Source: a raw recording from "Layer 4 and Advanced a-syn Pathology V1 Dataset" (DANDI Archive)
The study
Alpha-synuclein preformed fibrils, which seed Lewy-like aggregates, were injected into mouse primary visual cortex (V1), and neuronal calcium was later imaged there in vivo: layer 4 at 3-6 months, and Thy1-jRGECO1a mice at an advanced stage, 11-13 months.

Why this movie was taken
It is one of many runs, with visual stimulation or spontaneous activity, collected to follow V1 activity. This is live Thy1-jRGECO1a mouse 1218, 12 months after injection; the file does not say whether it received fibrils or was a control. The run is labelled DG, read as drifting gratings; stimulus times are not stored. Two-photon imaging of jRGECO1a, a red calcium indicator in excitatory neurons that brightens when they fire; it does not label aggregates. Left: fluorescence, fixed contrast. Right: same field, dF/F above each pixel's 30th percentile in the clip, black 0% to white +27%; fine speckle is noise, embossed edges are tissue motion. 150 frames, 0.4 s apart (0-59.6 s), each averaging 4 raw frames at 10 Hz; excerpt of raw frames 481-1080 of 1500. Rigidly aligned, smoothed in time and space; bleaching not corrected. Scale not recorded; orientation uncertain. Not selected for content, so it may be uneventful.

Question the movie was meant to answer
Does fluorescence in this V1 field change during the run, and if so where, when and how?

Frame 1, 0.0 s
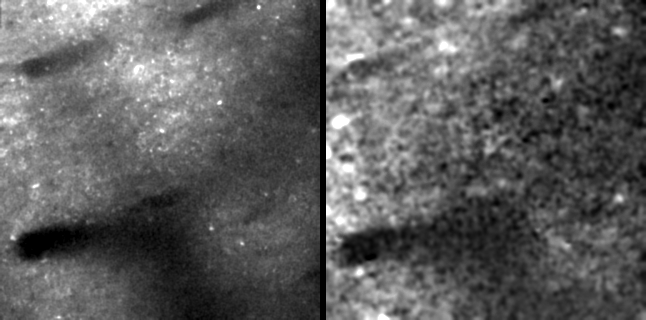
The excitatory neurons of this mouse's V1 carry jRGECO1a, whose fluorescence rises when spikes let calcium into the cell. The signal comes from cell bodies and from neuropil, the dense felt of dendrites, axons and synapses between them. In healthy V1, drifting gratings drive neurons according to their preferred orientation and direction, while arousal and locomotion shift activity across the whole population. The run asks whether such changes appear here, in cortex that may or may not contain synuclein aggregates.

At this moment neuropil glow dominates, and few somata stand out. Blood vessels, which lack indicator and absorb light, probably cause the dark elongated bands and the broad shadow. The small bright puncta could be boutons or cut-across processes, but in a mouse this old lysosomal indicator deposits or lipofuscin are just as likely.

The neuropil toward the left already sits modestly above its own baseline, and several compact spots there exceed it by at least about 27%. Those spots could be active cells or processes, but the bright streak along a vessel edge and a dark-bright pair nearby suggest tissue displacement. One frame cannot separate calcium from motion, or from a starting level not yet bleached; the time course must decide.

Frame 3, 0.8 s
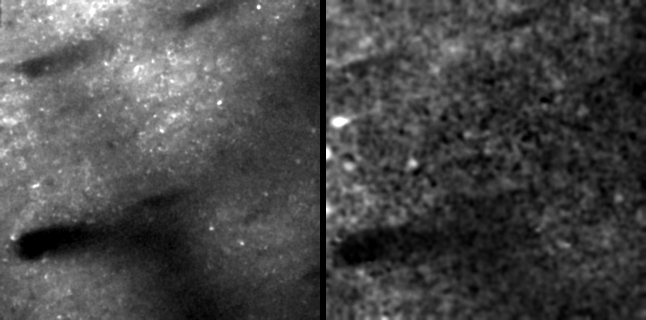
The population activity in this patch of V1 appears to be subsiding: within 0.8 s the neuropil loses roughly 40% of its elevation, most in the left half, yet still sits some 8% above baseline, and several compact spots fade with it. This is too fast and uneven for bleaching, the slow drift suggested earlier, but easily slow enough for jRGECO1a, whose half-decay after grating responses is only about 0.11-0.18 s in Thy1 lines (PMC6181368). Firing has therefore probably tapered rather than stopped. The end of a grating response or a dip in arousal could both do this. A small tissue shift may contribute, because the vessel outlines change slightly and the bright streak along one vessel edge fades too.

One compact body near the left edge does not follow, staying at the display ceiling in every frame. Its tapering extension suggests a soma and dendrite, probably still firing, though saturation hides any rise or fall. A smaller spot brightens to its right as the neuropil falls, but an adjacent dark patch leaves displacement possible.

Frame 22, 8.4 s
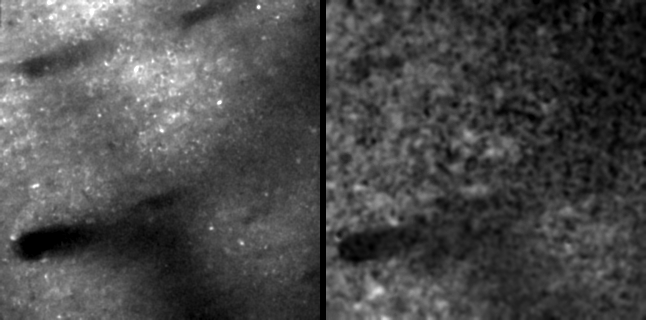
V1 excitatory neurons here are active in brief episodes, not at a steady level. After easing by 2.4 s, the neuropil on the upper-left side brightens to about 13% above baseline at 3.2 s, falls to about half that by 4.8 s, then rises again, more weakly, at 7.2 s. Because the rises return and reverse, bleaching cannot explain them. They are probably shared synaptic and dendritic calcium signals, driven by gratings or arousal; two episodes about 4 s apart, without stimulus times, cannot say which.

Individual cells take turns. The body near the left edge has faded by 2.0 s, so its firing ended soon after the last note. A spot right of centre flares at 1.6 s, another at upper left at 3.2 s and several more at 7.2 s, each gone within a second or two. Their compact size, different locations and mostly missing dark partners favour somatic calcium over motion, since the vessels stay put.

By 8.4 s the lower tissue on both sides of the broad shadow is brightening while the upper-left level holds, so a different group of inputs is probably coming on.

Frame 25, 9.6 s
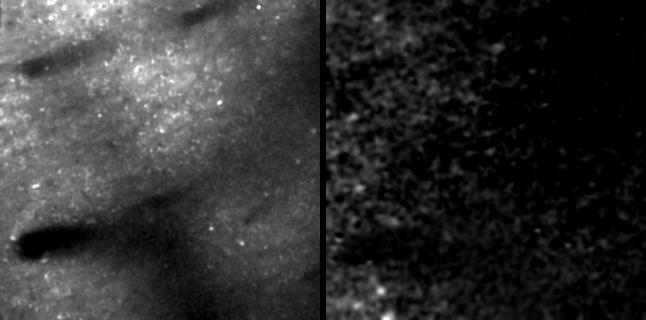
This V1 patch completes one more short, shared episode and then goes quiet. Neuropil calcium climbs to a peak at 8.8 s, strongest in the lower tissue on both sides of the broad shadow, then collapses to near or below baseline by 9.6 s, most completely on the right.

The fall probably reflects many inputs stopping together while calcium is cleared. Even the vessel shadow dims, as expected if out-of-focus neuropil contributes there. The many bright puncta, which look calcium-insensitive, keep their contrast through the collapse, so a change of focus or of overall brightness is unlikely to carry it.

A few compact spots outlast the neuropil. One at lower left reaches the display ceiling at 8.8 s and remains elevated at 9.6 s, beside another that is bright at the bottom edge. These are probably somata or dendrites that fired for longer, since calcium signals in Thy1-jRGECO1a neurons halve within about 0.2 s (PMC6181368). Gratings and arousal remain equally possible drivers.

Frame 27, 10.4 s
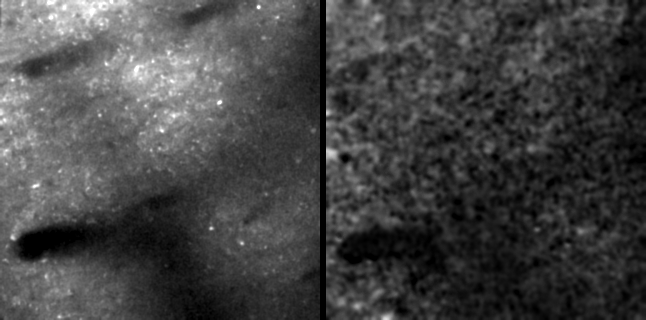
The V1 neuropil ends its quiet spell after less than a second. Calcium signal barely recovers by 10.0 s, then rises by several percent across most of the field by 10.4 s, including the right-hand tissue that had gone below baseline. The upper tissue gains about twice as much as the lower, reversing the lower bias of the episode before, and no individual soma clearly leads it. That pattern suggests weak input shared by many dendrites and axons, probably from a change in arousal or a grating onset.

A uniform gain in brightness is unlikely, because the steady bright puncta change much less than the neuropil. At the left edge a bright spot appears well apart from a dark one. They are too far apart to be the two sides of a displaced object, so they are more likely one source becoming active beside a soma that is silent and below its own baseline.

Meanwhile, the compact lower-left spots fade as the neuropil rises, consistent with calcium clearing after their own earlier firing; the one at the bottom edge remains elevated but weaker.

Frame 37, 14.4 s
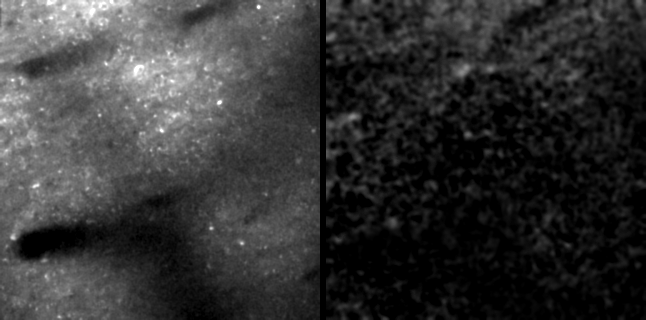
The active region of this V1 patch moves and then mostly falls silent. By 11.2-11.6 s the neuropil in the upper tissue strengthens while the lower tissue drops, so the weak field-wide rise does not stay shared. The signal evens out by 12.4 s, contracts toward the left by 13.6 s, and by 14.4 s is near or below baseline except along the upper edge. Shifting groups of inputs probably produce this sequence; the tissue stays in register and the steady bright puncta change by only a few percent, so tilting through the focal plane is a weaker explanation.

Single cells give firmer evidence. A compact spot right of centre flares at 11.2-11.6 s and is gone by 12.4 s without a dark partner, probably a brief burst; the same place brightened at 7.2 s, 4 s earlier. A short streak near the left edge, probably a dendrite, peaks around 13.6 s and is fading at 14.4 s. A ring-shaped soma in the bright central patch now stands above the quiet neuropil, suggesting recent firing.

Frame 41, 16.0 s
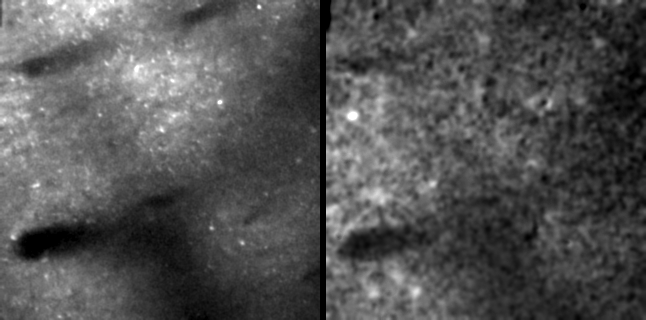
The V1 population stays quiet for about a second, then enters another shared active episode. Neuropil calcium remains near baseline until 15.2 s, begins rising on the left at 15.6 s and climbs steeply by 16.0 s across most of the field, still strongest on the left and weakest along the right edge.

Single cells join in. One of the lower-left spots near the bottom edge is faintly up at 15.2 s, before the surrounding neuropil, and its neighbour follows at 15.6 s. Near the left edge, a compact body jumps to the display ceiling at 16.0 s, probably a burst; its rounder outline makes the streak at 13.6-14.4 s more likely a soma than a dendrite.

The tissue moved too: an alignment gap opens at one corner, the ring-shaped soma blurs, and the otherwise steady bright puncta lose about an eighth of their contrast. If the animal moved, arousal or locomotion becomes a likely driver, but a focus change may alter the size of the rise, and a grating remains possible.

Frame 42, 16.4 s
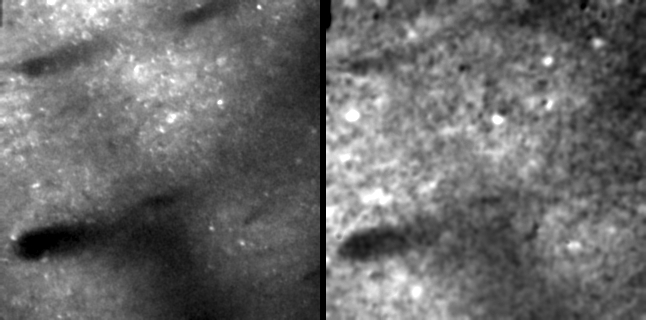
The shared episode is still building, and more V1 excitatory neurons are firing within it. Between 16.0 and 16.4 s neuropil calcium rises again across most of the field, from about 11% to 17% above baseline, now including central tissue and the area right of the broad shadow, while the upper-right edge lags. Synaptic and dendritic activity has probably become more widespread, rather than passing from one patch to another as at 11-14 s.

Single cells join abruptly. A compact body in the central patch goes from indistinguishable to the display ceiling within 0.4 s and also brightens in raw fluorescence, so it probably fired a burst. Two more spots flare toward the upper right and another at lower right, while the left-edge body stays saturated. A smaller spot with a dark partner is better read as displacement.

The corner alignment gap persists and the steady puncta remain blurred, but hardly more than at 16.0 s. The further neuropil rise is therefore probably mostly calcium, although some focus effect remains. Such joint recruitment fits arousal or a grating.

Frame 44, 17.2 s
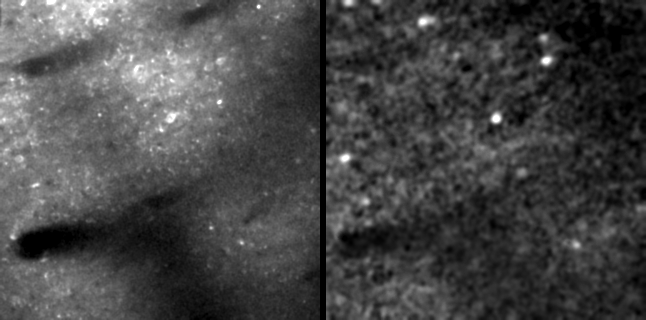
The shared episode peaks at about 16.4 s and then shuts down, slowly and then fast, while a few excitatory neurons stay active. Neuropil signal eases from about 17% to 15% above baseline by 16.8 s, then halves to about 8% by 17.2 s, lowest along the upper right. Synaptic input has probably dropped across the patch while calcium is cleared. However, the corner alignment gap closes, the ring-shaped soma sharpens and the steady puncta regain their contrast in the same final step, so the tissue also settled back and focus contributes to the height of this episode.

The cells end separately. The left-edge body fades by 16.8 s and is gone by 17.2 s, and the lower-left spot has already gone by 16.8 s. The central body and an upper-right spot peak at 16.8 s, after the neuropil, and with another spot near the left edge remain bright at 17.2 s, while an upper-left spot strengthens as the neuropil falls. Those opposite courses favour individual firing over a uniform gain change.

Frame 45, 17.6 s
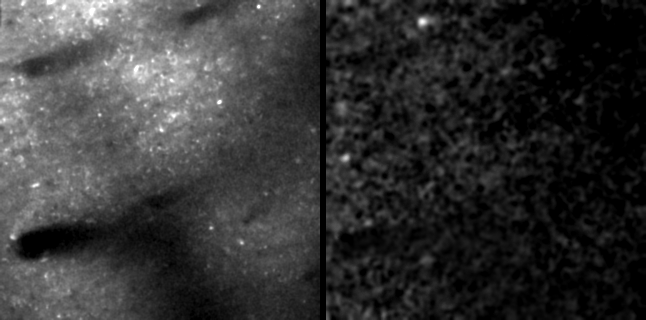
The V1 patch keeps falling toward quiet, and nearly all of the excitatory cells that outlasted the shared episode fall silent with it. Neuropil calcium is down to a few percent on the left and at or below baseline across much of the right half, so shared synaptic drive has probably stopped while remaining calcium is cleared.

The central body drops from the display ceiling to background within 0.4 s and dims in raw fluorescence too; the upper-right pair and lower-right spot also vanish. That speed is expected once firing stops, because in Thy1-jRGECO1a mice the signal halves in about 0.11-0.18 s (PMC6181368), and it means the central body stayed bright until now by firing, not by slow clearance. The ring-shaped soma and vessel outlines hold their places and the steady puncta keep their contrast, so neither sideways motion nor focus explains so synchronous a loss.

Only the upper-left spot and a left-edge spot persist, both weaker, consistent with calcium decaying after their last firing.

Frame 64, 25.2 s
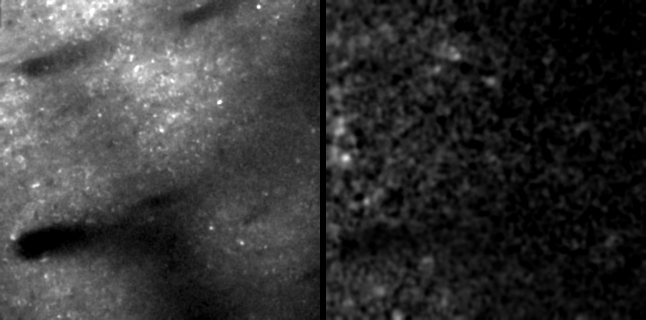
The V1 patch sinks further into quiet, then recovers through two separate shared episodes while one excitatory cell is repeatedly active. From 18.4 to 19.6 s neuropil calcium is at or below baseline almost everywhere. It rises on the left and in the lower tissue from 20.0 s, holds near 6% from 20.4 to 21.6 s, drops to baseline by 22.4 s, rises again across the field to about 7% at 23.2 s, and falls once more by 24.4 s. At 25.2 s modest activity remains on the left while the right is silent. The steady bright puncta change by only a few percent and do not follow these swings, so gain or focus explains little of them.

The left-edge spot vanishes at 18.8 s, reappears in place by 20.0 s, ahead of the wider rise, peaks at 20.4 s and stays up through 25.2 s, weakest near 22.4 s. Renewed firing, probably in a soma, explains this well. The central body and two other left-side cells brighten with it at 20.4-21.2 s, about 4 s after the same cells flared at 16.4-16.8 s. A different group is bright near 23.2 s, including a source at the vessel tip that coincides with a persistent bright punctum. Return of one set of cells after 4 s would fit a repeating stimulus, though a single repeat could be chance.

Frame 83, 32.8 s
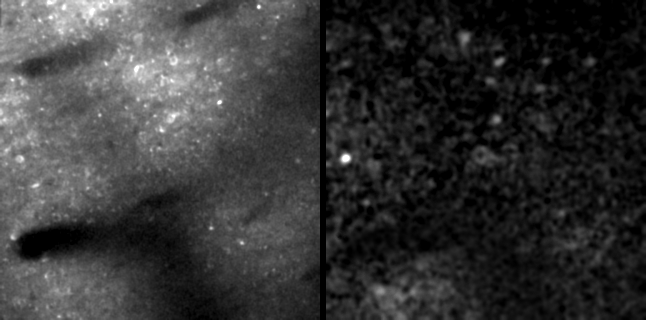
The V1 population cycles through two more shared episodes, each ending in a near-complete trough, and is already recovering, while individual neurons follow their own timing. Neuropil calcium spreads from the left into the upper tissue by 26.4 s, wanes slowly, and reaches baseline almost everywhere at 29.6-30.0 s. A weaker episode confined mostly to the upper tissue peaks at 30.8 s and is over by 31.6 s; by 32.4-32.8 s the field partly recovers, including the lower left. Bleaching cannot explain troughs that reverse. Arousal or stimulus-linked input could, but a vessel branch changes outline around 31.6 s, so focus may contribute there.

Two compact sources, one a soma at the upper border of the central patch, stay elevated from 30.4 to 31.6 s as the neuropil collapses, probably reflecting continued firing. The left-edge cell falls silent after 25.6 s, is faintly up near 29.2 s, and reappears in place at 32.0 s, reaching the display ceiling at 32.4 s. It also brightens in raw fluorescence as a small ring, supporting a soma firing a fresh burst. Another weak ring near the centre of the field fits indicator in cytoplasm around a darker nucleus.

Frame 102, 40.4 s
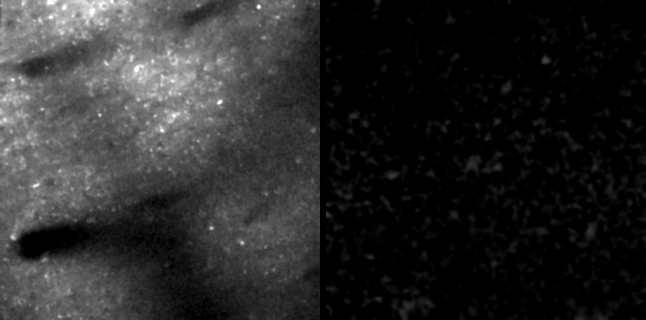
The V1 patch passes through its deepest field-wide trough so far, and the drop is probably mostly a real fall in neuropil calcium. At 34.0 s signal is about 8% lower than at 32.8 s almost everywhere, and the left-edge cell fades too. The loss scales with how bright the neuropil is, so stray light did not cause it, while the steady bright puncta lose only about 1%, which a gain change or blood absorption would have dimmed as much as the neuropil. Waning synaptic drive, with arousal or between gratings, fits better. Signal recovers by 35.2-36.4 s, strongest in the upper-right tissue, collapses again at 38.0 s, returns modestly at 39.2 s and is low at 40.4 s.

Two cells keep their own timing. The left-edge soma is bright again at 36.8 s, probably a fresh burst, then faint at 38.0 s and gone by 39.2 s. A ring-shaped central soma is bright at 36.8 s, stands out weakly through the 38.0 s trough, brightens again by 38.8-39.2 s and has faded at 40.4 s, suggesting repeated or sustained firing.

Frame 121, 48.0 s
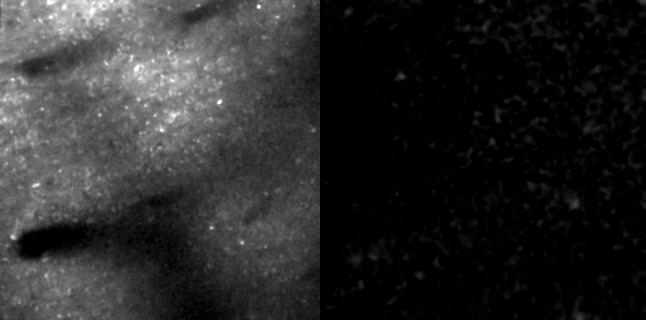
The V1 patch alternates between near-silence and weak shared activity, with different cells active at different moments. At 40.8-41.2 s neuropil calcium is at or below baseline almost everywhere, yet three compact sources across the upper tissue flare together with the central soma, probably firing bursts. The upper three still stand out at 41.6 s and are gone by 42.8 s. Their rise against a field-wide loss cannot come from uniform gain and is hard to explain by focus alone.

Neuropil then recovers, first on the right and by 44.0 s also at lower left, and peaks at 44.4-44.8 s. The central soma and the rightmost of the upper three flare again in place then, nearly 4 s after their last burst. An almost complete trough follows at 45.6-46.0 s. By 46.8 s signal rises weakly across the upper half of the field, with an upper-left spot and small clusters in the central patch, and by 47.6-48.0 s it has subsided.

Since 34 s the deepest troughs have come about 4 s apart, near 34, 38, 42 and 46 s, and individual cells return at a similar interval. That points to a repeating drive such as a grating cycle. The steady bright puncta change by only about 1% while the neuropil falls 6-7%, so gain or focus cannot be the main source of the rhythm. These rises are weaker than at 16 s; bleaching may lower them but cannot cause the reversals.

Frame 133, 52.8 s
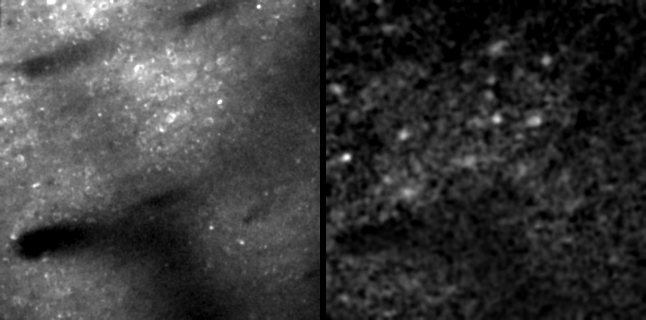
The V1 patch moves from near-silence to renewed shared activity, with different excitatory neurons firing in turn. At 48.8 s two cells, one in the central patch and one to its upper right, flare while the neuropil is weak. Both also show raw fluorescence, the central one as a ring, so they are probably somata firing bursts. They dim by 49.6 s as a different set of at least six compact sources rises. Most of those peak at about 50.0-50.4 s, and one stays bright until 51.2 s, then decays, as expected when calcium clears.

By 52.8 s neuropil calcium has risen broadly, most in the central and left tissue. The two 48.8 s cells reappear in place, along with a stronger left-edge soma, which was faint at 48.8 s. The upper-right cell has now flared near 41, 45, 49 and 52.5 s, and the central soma beside it each time, with another set of cells firing in between. Repeats this regular fit orientation- or direction-selective responses to gratings on a cycle of about 4 s, although stimulus times are needed to prove it. Arousal alone would not be expected to keep such regular time, and focus or gain changes cannot easily explain cells alternating in this way.

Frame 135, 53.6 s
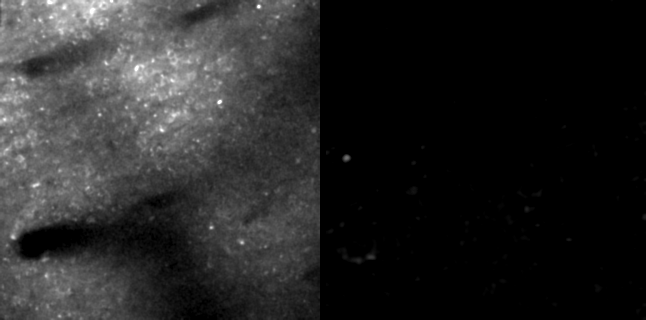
The shared episode ends in two steps, both probably neuronal. By 53.2 s neuropil calcium has weakened, most completely in the upper tissue, while the central and lower tissue keeps some. Most of the active cells dim too, each by a different amount, as expected if firing stops and calcium is cleared at different rates.

By 53.6 s almost everything is at or below baseline, about 9% lower than at 52.8 s. The ring-shaped somata in the central patch lose their outlines in raw fluorescence, but the steady bright puncta around them keep nearly all their contrast, so the imaging plane has not shifted much and the vanished cells have probably gone quiet. A thin bright rim along the large vessel's lower edge marks only a small sideways offset that was already present at 52.4 s. Synaptic drive to the patch has probably stopped, as between two stimuli or with a dip in arousal. Only the left-edge soma clearly stays up, though weaker, consistent with decaying calcium after its burst.

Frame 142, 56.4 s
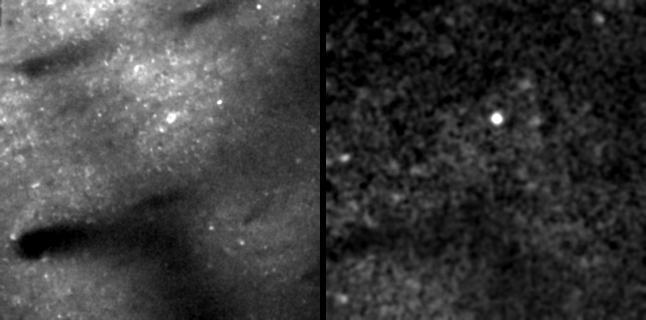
The V1 patch comes out of its trough in two stages: a few cells light up first, then the neuropil rises more widely. Calcium signal is lowest at 54.0 s, when even the left-edge soma has almost faded. By 55.2 s a compact source right of the central patch and another near the upper-right edge stand out, while the left neuropil stays at or below baseline. Both are weaker by 56.4 s although the neuropil has risen, so they are probably somata whose earlier firing is ending.

The broad rise at 56.0 s is less secure: the rim along the large vessel disappears and an edge alignment gap opens in the same step, so a focus shift probably adds to any synaptic drive.

Individual bursts follow. At 56.4 s a central cell, only weakly up at 56.0 s, reaches the display ceiling and brightens in raw fluorescence, and the left-edge soma returns. Both jumps come after that main shift, which favours fresh firing, perhaps driven by arousal or a grating.

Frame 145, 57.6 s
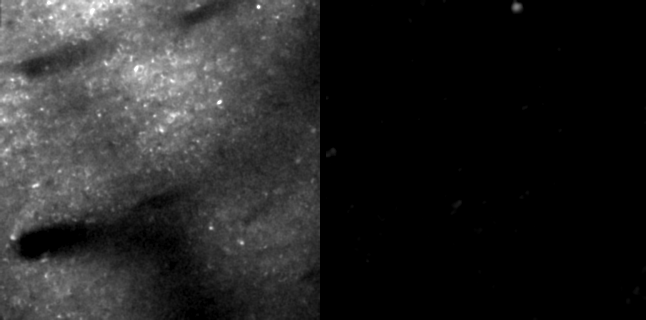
The V1 patch slides into another deep trough, and the cells that had just fired fade within it at different times. Neuropil calcium weakens first at the upper right by 56.8 s, is mostly gone from the right half by 57.2 s while the left keeps a little, and is at or below baseline almost everywhere by 57.6 s. Waning synaptic input explains the uneven start and probably most of the final loss: the steady bright puncta regain a little contrast as the neuropil falls, the opposite of what lower gain or blood absorption would do. That small gain in sharpness, also seen in a vessel branch, shows the tissue still settling after the earlier shift, so focus may contribute a minor part.

The central cell stays at the display ceiling through 56.8 s, dims to a weak ring in raw fluorescence by 57.2 s and is lost by 57.6 s. That fits the end of a burst followed by calcium clearance. The left-edge soma fades earlier.

One source at the upper edge goes the other way, strengthening at 57.2 s and persisting at 57.6 s. Uniform gain cannot do that, so it is probably a cell firing, although its place beside a vessel leaves local movement possible.

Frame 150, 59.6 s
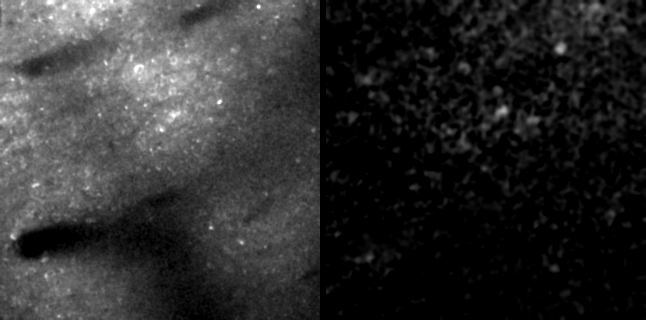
The V1 patch recovers from its trough in a weak shared episode, and by the last frame a few cells outlast it. Calcium signal stays at or below baseline at 58.0 s while the upper-edge source dims, and that source is barely distinct by 58.4 s, as expected if its firing had ended. Neuropil then rises faintly on the right, peaks across the upper tissue at 58.8 s and wanes by 59.6 s. Synaptic drive probably returned briefly, but a vessel branch loses sharpness, so focus may contribute.

Single cells follow separate courses. An upper-right spot emerges at 58.8 s, peaks at about 59.2 s and stays bright. A central spot strengthens through 59.6 s as its right-hand neighbour and the neuropil fade, and it brightens in raw fluorescence too. These are probably somata firing.

So fluorescence does change during the run, in brief shared episodes and separate cell bursts, and several cells return about every 4 s. That regularity makes a repeating grating the likeliest driver of part of the activity, but without stimulus times it is not proven, and without group identity nothing can be credited to synuclein pathology.

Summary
Excitatory neurons in this V1 patch report firing through jRGECO1a: spikes admit calcium, and fluorescence falls as it is cleared, halving in about 0.11-0.18 s in Thy1 lines (PMC6181368). Neuropil pools the calcium of many dendrites and axons, while somata report single cells. Neuropil was already elevated at 0 s, then rose in brief episodes, including upper-left at 3.2 s, lower tissue at 8.8 s, most of the field at 16.0-16.4 s (about 17%), 20.4-21.6, 23.2, 44.4-44.8 and 52.8 s, and the upper right at 36.0 s. Between them it fell to or below baseline, for example at 18.4-19.6, 22.4, 29.6-30.0, 34.0, 38.0, 42.0, 45.6-46.0, 54.0 and 57.6-58.0 s. Individual cells kept their own timing, but many recurred about every 4 s: an upper-right cell peaked at 16.8, 41.2, 44.8, 48.8 and 52.4 s, usually with a central soma, while another set fired in between. Late episodes were generally weaker, to which bleaching may contribute. Tissue movement is evident at 16.0-16.8 and 55.6-57 s and alters the size of those changes; elsewhere steady bright puncta show that most of the neuropil swings are not gain or focus.

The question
The movie answers where and when, and partly how. Fluorescence clearly changes. Neuropil changes over much of the field within about a second, often unevenly: compare 0.0 s with 14.4 s, and 16.4 s with 17.6 s. Compact sources change locally, most clearly near the left edge and in the central patch (16.8, 32.4, 48.8, 52.8, 56.4 and 59.6 s). Their separate timing, and ring shapes in raw fluorescence at some of these times, make neuronal calcium the best explanation. The 4 s recurrence across cells also appears in three other 12-month grating runs of this dataset, one of them from this mouse, but not in a spontaneous run from another mouse, nor in this mouse's 11-month run. A repeating grating is therefore the likeliest driver of part of the activity. It is not proven: without stimulus times and locomotion, arousal cannot be separated, and without group identity the movie says nothing about synuclein pathology.

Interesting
1. The left-edge soma brightens repeatedly in one place, including 16.8, 20.4, 32.4, 36.8, 44.4, 49, 52.8 and 56.4 s, almost all close to multiples of 4 s apart. It and its partners may be tuned to one part of a grating cycle, and the cells firing about 2 s later to another. Recurrence: sure; stimulus locking: likely. Test by aligning the traces to grating direction and locomotion, and comparing with spontaneous runs in this mouse.

2. Some troughs are nearly field-wide (34.0, 46.0, 54.0, 58.0 s). Neuropil falls by 7-10% while fixed bright structures change by only about 0-2.5%, and the loss scales with tissue brightness. Falling neuropil activity, in and out of focus, fits this better than vessel dilation absorbing light, stray light or axial motion. Shared loss: sure; neuronal origin: fairly sure. Test with a calcium-independent fluorophore imaged simultaneously, vessel-diameter measurements, and a reference z-stack.

3. Many bright puncta keep the same positions and similar brightness from 0 to 59.6 s while neuropil varies. In other Thy1-jRGECO1a mice the indicator accumulates in lysosomes (PMC6181368), in LAMP-1-positive puncta when virally expressed (PMC4846379), so that is the likeliest identity; age-related lipofuscin, possibly altered by pathology, could add to them. Stability: sure; identity: likely but unproven here. Test with emission spectra or fluorescence lifetime, then LAMP1 and phospho-synuclein staining in fibril-injected and control mice of the same age.

